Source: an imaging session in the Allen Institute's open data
# A motor cortex neuron that paid off from the second trial

Two neurons in the upper motor cortex of a resting mouse were bursting every four or five seconds. Thirty seconds later a task began, and both had fallen silent. A third neuron, nearly silent at rest, had been wired to a water port so that its activity pulled the port toward the mouth. It fired a large burst on the second trial, before the task had delivered any water, and the mouse was rewarded on that trial and on all 98 that followed.

Experiments of this kind usually show a neuron being strengthened by reward. This one did not strengthen. The session shows instead a patch of cortex that seems already to hold a usable solution. One set of cells gives way to another as the task starts. A small group then fires at the start of almost every trial, and the rewarded neuron joins it less than half the time. When it misses that chance, the group subsides and fires again about every two seconds, and the rewarded neuron joins these repeats about as often as it joins the first.

## The circuit and the task

Layer 2/3 of primary motor cortex combines input from sensory cortex, frontal cortex and thalamus, and excites the deeper neurons that carry commands out of the cortex. A brain-computer interface gives one of its cells a direct effect on the world. In published work with this task, mice raised the activity of the chosen cell, called the conditioned neuron, 2.2-fold within 40 trials, while most other cells changed little (Daie and colleagues, 2026, bioRxiv preprint). That study chose neurons with weak trial-start responses.

Here, 23 hand-picked cells were followed 125 micrometres below the surface in a seven-month-old female mouse whose excitatory neurons made the calcium indicator GCaMP6s. Four usable minutes of rest preceded 100 trials lasting about 18 minutes in all. Each trial began with the port withdrawing, followed 0.18 seconds later by a tone. The conditioned neuron then had ten seconds to bring the port back six millimetres, and the brighter the cell, the faster the port came. A lick released the water. The next trial waited until the neuron had been quiet for half a second. The mouse's earlier training is not documented. The rig seems to have been cycling during rest, with the same neuron already selected, so cues or water in that period cannot be ruled out.

About 2.4 seconds after each reward, a blue light, logged as photostimulation, came on for a variable 0.8 to 4.4 seconds, during which the cells could not be seen. The records do not say where it was aimed or whether it acted on a light-sensitive protein.

Activity is given in noise units, meaning multiples of a cell's own frame-to-frame measurement noise. A burst is a rise of at least 2.5 units within 0.3 seconds, and probably reflects several spikes. The names given to groups of cells describe when they fired here and are not established cell types.

## The task changes which cells are active

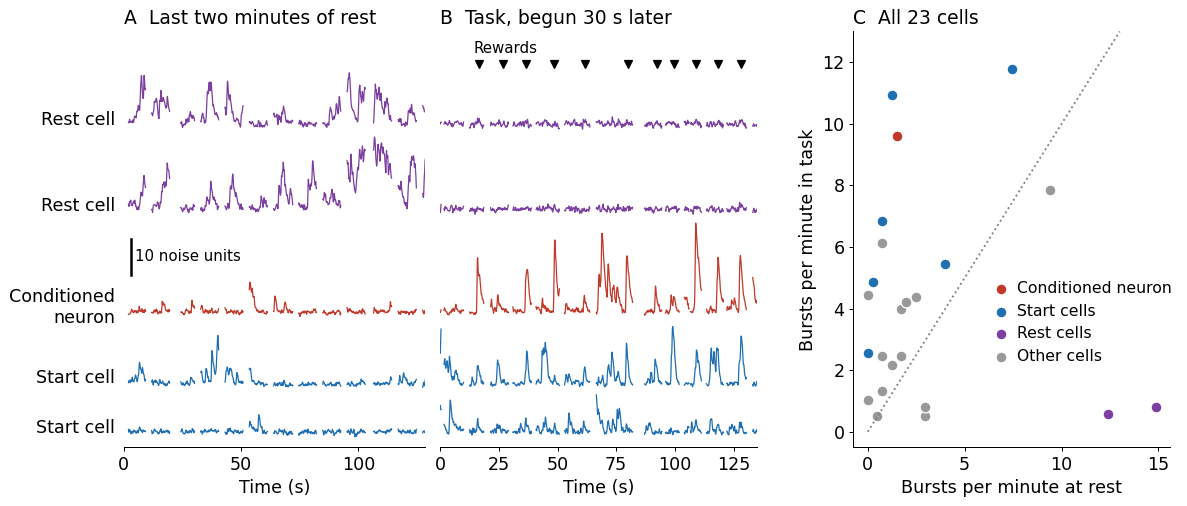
The two busiest cells at rest (purple; gaps in the traces are mostly light pulses) produced 14.9 and 12.4 bursts per minute. In the task they produced 0.8 and 0.6, a fall of about 95 percent, and they were already quiet on the first trial. The conditioned neuron went the other way, from 1.5 to 9.6 bursts per minute, and its typical burst doubled in size from 3.4 to 7.4 units.

Ten of the 23 cells burst more often in the task and four less often, beyond what shuffled stretches of the recording produced. The average rate changed only modestly, from 3.0 to 4.2 per minute. A cell's rate at rest said nothing about its rate in the task (rank correlation −0.02). The circuit mainly redistributed its activity.

The two rest cells had not simply slipped out of view. Each still gave an occasional full-sized burst during the task, up to 7 units in one and 14 in the other. Nor does the light explain their silence, because they kept firing through the last two minutes of rest, when the light was apparently already being pulsed.

A change this quick points to a change of state, such as arousal or posture. There is a precedent in layer 5B of motor cortex. When a mouse starts moving, some neurons there go quiet because their membrane potential fluctuates less, while others gain excitation that depends on noradrenaline (Schiemann and colleagues, 2015, Cell Reports). Something similar may operate here, although neither pupil nor body movement was available to test it.

## Six cells answer the start of a trial, and the conditioned neuron sometimes joins

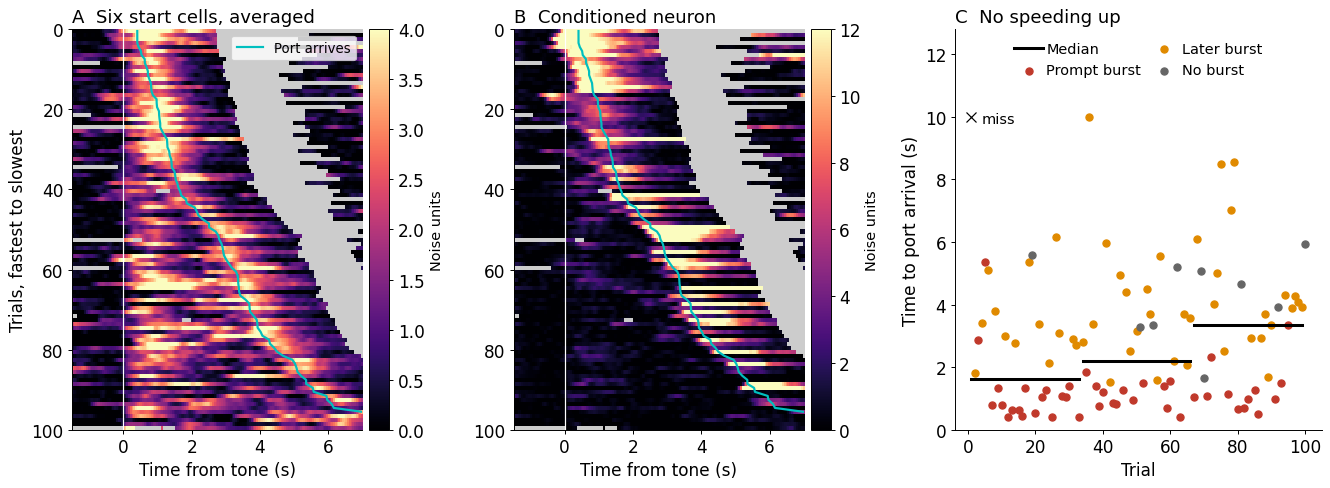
Six cells, the start cells, responded dependably when the port withdrew and the tone sounded (panel A; grey marks periods when the cells could not be seen). Their average rose by more than half a unit on 87 of 96 measurable trials, against a third of randomly chosen moments. They and the conditioned neuron were the seven strongest responders in both odd and even trials. Their rise was about five times that of the diffuse background glow seen in quiet cells.

The six came on in a staggered order, reaching half their peak 0.06, 0.13, 0.20, 0.30, 0.32 and 0.50 seconds after the tone. The earliest is so early for this slow indicator that the moving port, or the mouse's reaction to it, is a likelier trigger than the tone.

The conditioned neuron was much less dependable (panel B). On 43 trials it was strongly active within a second of the tone, and the port arrived in a median of 1.0 seconds. Eight of these prompt bursts began before the port even withdrew. On 47 trials it burst only later, and the port took 3.7 seconds. On the remaining ten, including the single miss, it gave no detectable burst. Slow trials were not simply trials on which the circuit ignored the cue. The start cells still rose by 1.8 units when the conditioned neuron failed to fire promptly, compared with 2.5 when it did.

The conditioned neuron was only loosely tied to the group. With the average trial pattern set aside, the start cells fluctuated together with a mean correlation of 0.21, against 0.07 for a typical pair and 0.12 between them and the conditioned neuron. Its closest partner, at 0.29, was not a start cell. All 22 other cells together predicted just 16 percent of its total variance on held-out trials. Their activity before the tone did not forecast a prompt burst either, scoring 0.55 on a scale where 0.5 is chance.

One plausible arrangement is that a shared input reaches all seven cells, but brings the conditioned neuron only close to its threshold for bursting. Input from cells outside this small sample would then decide each trial.

## The start cells surge repeatedly, and late bursts ride those surges

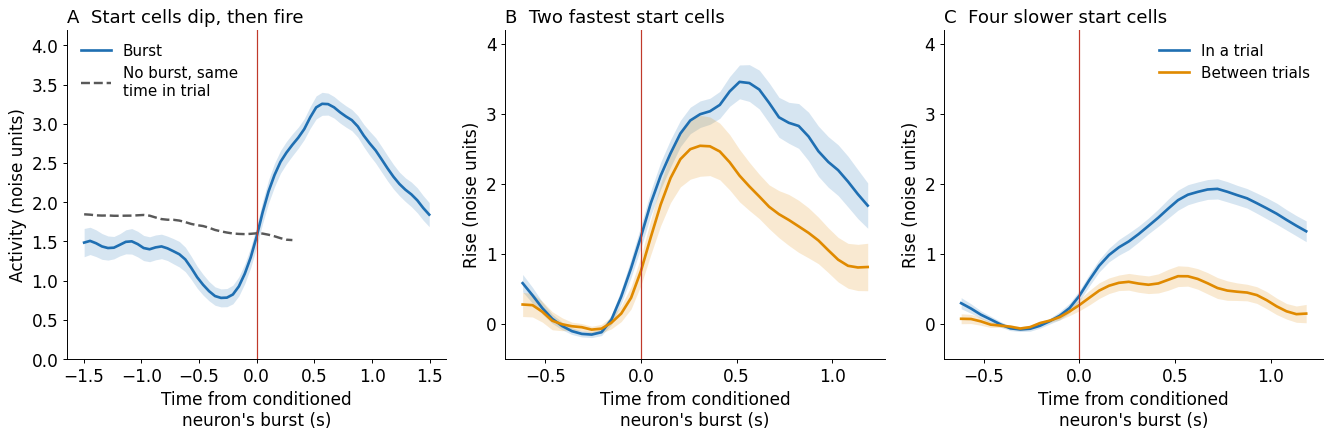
The conditioned neuron fired 42 bursts more than 1.5 seconds into a trial, with no new cue to prompt them. These bursts did not crown a gradual build-up. In the half second before them, the start cells fell from 1.44 to 0.86 units, and then they surged to about 3 (panel A). At the same moment in trials without a burst the fall was only 0.18 units, against 0.58 here, and the difference survived removal of the background glow.

The lull belongs to the start cells' own pattern. On slow trials the group surged again and again, a median of 2.1 seconds apart, counting any rise of one unit in 0.3 seconds. Nine in ten late bursts came with such a surge, but only 25 of 61 late surges came with a burst. That share, 41 percent, matches the 43 percent for surges at the cue. The dip was at least as deep before surges without a burst. A large burst simply ended the series.

When the conditioned neuron did join, the two fastest start cells rose essentially with it. They reached half their peak 0.03 and 0.08 seconds after its burst began, and it reached its own at 0.09. Their rise was under way before the burst could move the port. Water followed a median of 0.55 seconds after the burst began.

The order seen at the cue was not replayed. The cell that came last after the tone was now among the first, at 0.05 seconds, and the cell that had been third came last, at 0.36. The start cells therefore do not behave as a fixed chain. Their surge also bore no relation to the size of the conditioned neuron's burst (rank correlation 0.00), although those bursts commonly ranged from 3.5 to 23 units. The cells shared the timing of the event but not its strength.

The pattern looks like stopping and trying again. My guess is that the mouse repeats a discrete action, perhaps a movement of the forelimb or face, and that each repeat has about two chances in five of recruiting the conditioned neuron. A local explanation is also possible, in which a pause lets inhibition or adaptation wear off.

## Part of the group fires even when nothing can be gained

The conditioned neuron also burst between trials, when it could not earn water and the port was already at the mouth. These bursts separate activity that accompanies the neuron from activity that depends on the port's approach and the reward.

In 32 such bursts, the two fastest start cells still rose by 1.9 units, about two thirds of their 2.9 during trials (panel B above). The four slower cells rose by only 0.55, about a third of their 1.57 (panel C), and about half of that small rise was background glow. Bursts between trials were smaller and came mostly early in the session, but the shortfall in the slower cells remained after allowing for both. Only five of these bursts were accompanied by licks on the port.

The group thus seems to have a core that fires with the conditioned neuron whatever the outcome, and an outer part that depends more on a trial being under way. The slower cells may receive sensory news of the approaching port, or take part in preparing to lick.

## The conditioned neuron did not grow stronger

Across the first, middle and last thirds of the session, the conditioned neuron's median burst during trials measured 9.7, 8.0 and 9.9 units. Its peak showed no trend within the first 40 trials either. Prompt bursts numbered 18, 13 and 12. The port's median travel time lengthened from 1.6 to 2.2 to 3.4 seconds, a weak trend amid wide scatter (rank correlation 0.21, p = 0.04, or p = 0.09 counting the opening miss; panel C of the second figure). The mapping from cell to port stayed the same throughout.

Bursts between trials, which only postponed the next chance of water, did become rarer. They fell from 29 to 9 to 3 across the thirds. A few long early waits account for most of this. The mean wait between the light and the next tone shrank from 4.6 to 2.8 seconds, while the median stayed near 2.4.

This could be learned restraint, but the evidence is thin. The bursts came in runs confined to 18 waiting periods, and each burst prolonged the wait in which more could occur. Within a fixed two seconds after the light, the decline was not significant. Fading thirst could explain both the calmer waits and the slower trials, and licks per reward did fall from about 23 to 18.

There was also little pressure to improve. The level at which the port began to move lay only 1.1 noise units above the neuron's baseline, so noise and background glow could nudge it along. Nine rewards arrived without a detectable burst, after a median of 4.7 seconds. Fed into a reconstruction of the port's control rule, the neuron's resting signal would have earned water in about 37 percent of ten-second stretches. Its slightly brighter task signal, with the bursts cut out, would have succeeded in three quarters. At most 3 percent of either would have done so within 2.5 seconds, as half of the real trials did. The neuron supplied real speed, but a 99 percent success rate says little about skill.

With failure almost absent, and a neuron that often fired at the cue already, there may have been little to drive the strengthening seen in other sessions. The light after every reward could also have interfered with it.

## Drinking hands activity to other cells

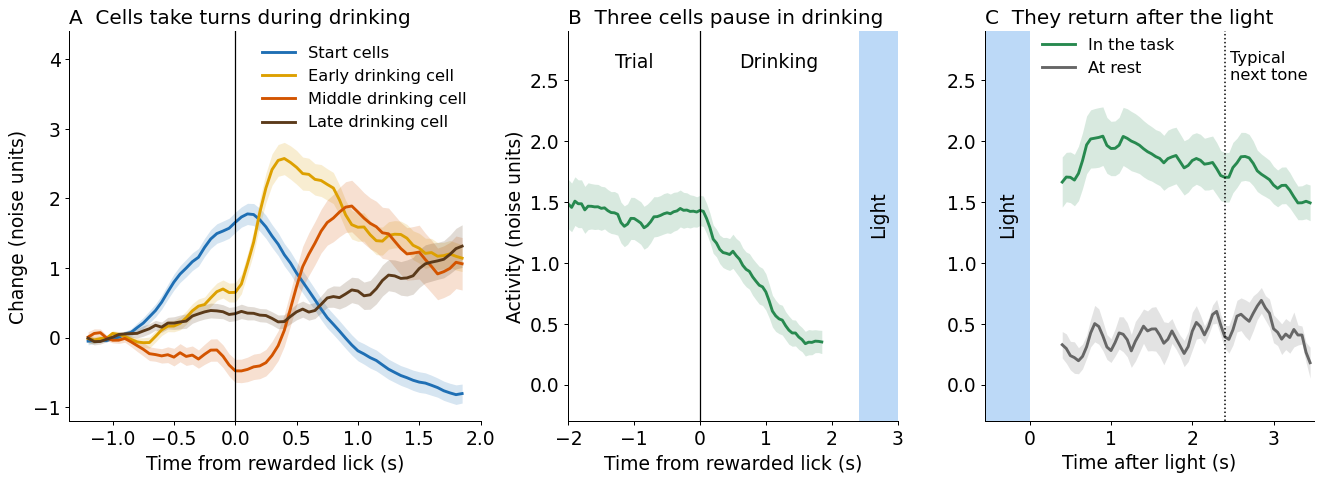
Once water arrived, the mouse licked at an average of 7.7 licks per second for a median of 2.8 seconds. The start cells shut down. Their average burst rate fell from 21 per minute around the cue and 10 later in the trial to 1 during drinking, and the conditioned neuron's fell almost as low. Vigorous licking is evidently not what drives them.

Four other cells took over in turn (panel A shows three). Two reached half their peak within 0.2 seconds of the rewarded lick, a third at 0.54 seconds, and a fourth after a second or more, still climbing when the light came on. The progression from early to late held in both odd and even trials. Each cell responded to only some rewards, between 24 and 56 of the 99, so the sequence is an average tendency.

The licking itself changed as these cells took turns, slowing from 9.5 licks per second at first contact to 6.6 two seconds later. The cells may follow that change in movement, or stages of the bout such as contact, tasting and swallowing. Motor cortex neurons are known to respond to reward, although in one conditioning study pyramidal cells lost that response with training (Lee and colleagues, 2022, eLife). Here water and licking nearly always came together, and the cells could be following either.

## Three cells pause for drinking and return after the light

Three further cells fell quiet during drinking and were active again once the light had gone off (panels B and C). Their average sank from 1.4 units before the reward to 0.3 before the light, and stood at 1.9 after it. At least one exceeded 2 units after 49 of 93 pulses. They burst 5.8 times per minute while the mouse waited, 4.5 during trials and 1.1 during drinking, and only one clearly preferred waiting to trials. Two of them fluctuated closely together, at rest as well as in the task, and could be parts of one neuron.

It would be natural to call their return a rebound from the light. However, their average did not rise after 11 comparable pulses at rest, and their response did not grow with the length of the pulse. The light covered the end of the licking bout on most trials, so these cells are more probably held down during drinking and resume when it stops. An effect of light that appears only in the engaged animal remains possible, since no trial went without it.

No other effect of the light was evident. At rest no cell changed consistently after it, although the conditioned neuron's largest resting signal did follow one pulse. In the task, pulse length did not predict the speed of the next trial (rank correlation −0.08).

Daie and colleagues found that learning-related changes in connectivity concentrate in neurons active before a trial begins. These three cells are active then, though not only then. Their activity did not predict how quickly the next port arrived, so this session gives no sign that they prepare the conditioned neuron's burst.

## How far the picture reaches

These are 23 chosen cells in one mouse, and the sizes of the groups are not estimates for motor cortex as a whole. Slow brain motion explained at most 7 percent of any cell's variance, but fast motion could not be checked. The focal plane shifted by a few micrometres near trial 32, when several neighbouring cells changed their apparent responsiveness, so I do not count their slow changes as learning.

Within those limits, the circuit alternated between start cells and drinking cells, with a third set pausing for each drink, while the cells that had dominated rest stayed out of it. The conditioned neuron was an intermittent member of the start group from the second trial onward. The likeliest reading is that the mouse earned its water by calling up a pattern of activity it already had, and calling it up again until the conditioned neuron joined in or the port crept within reach.

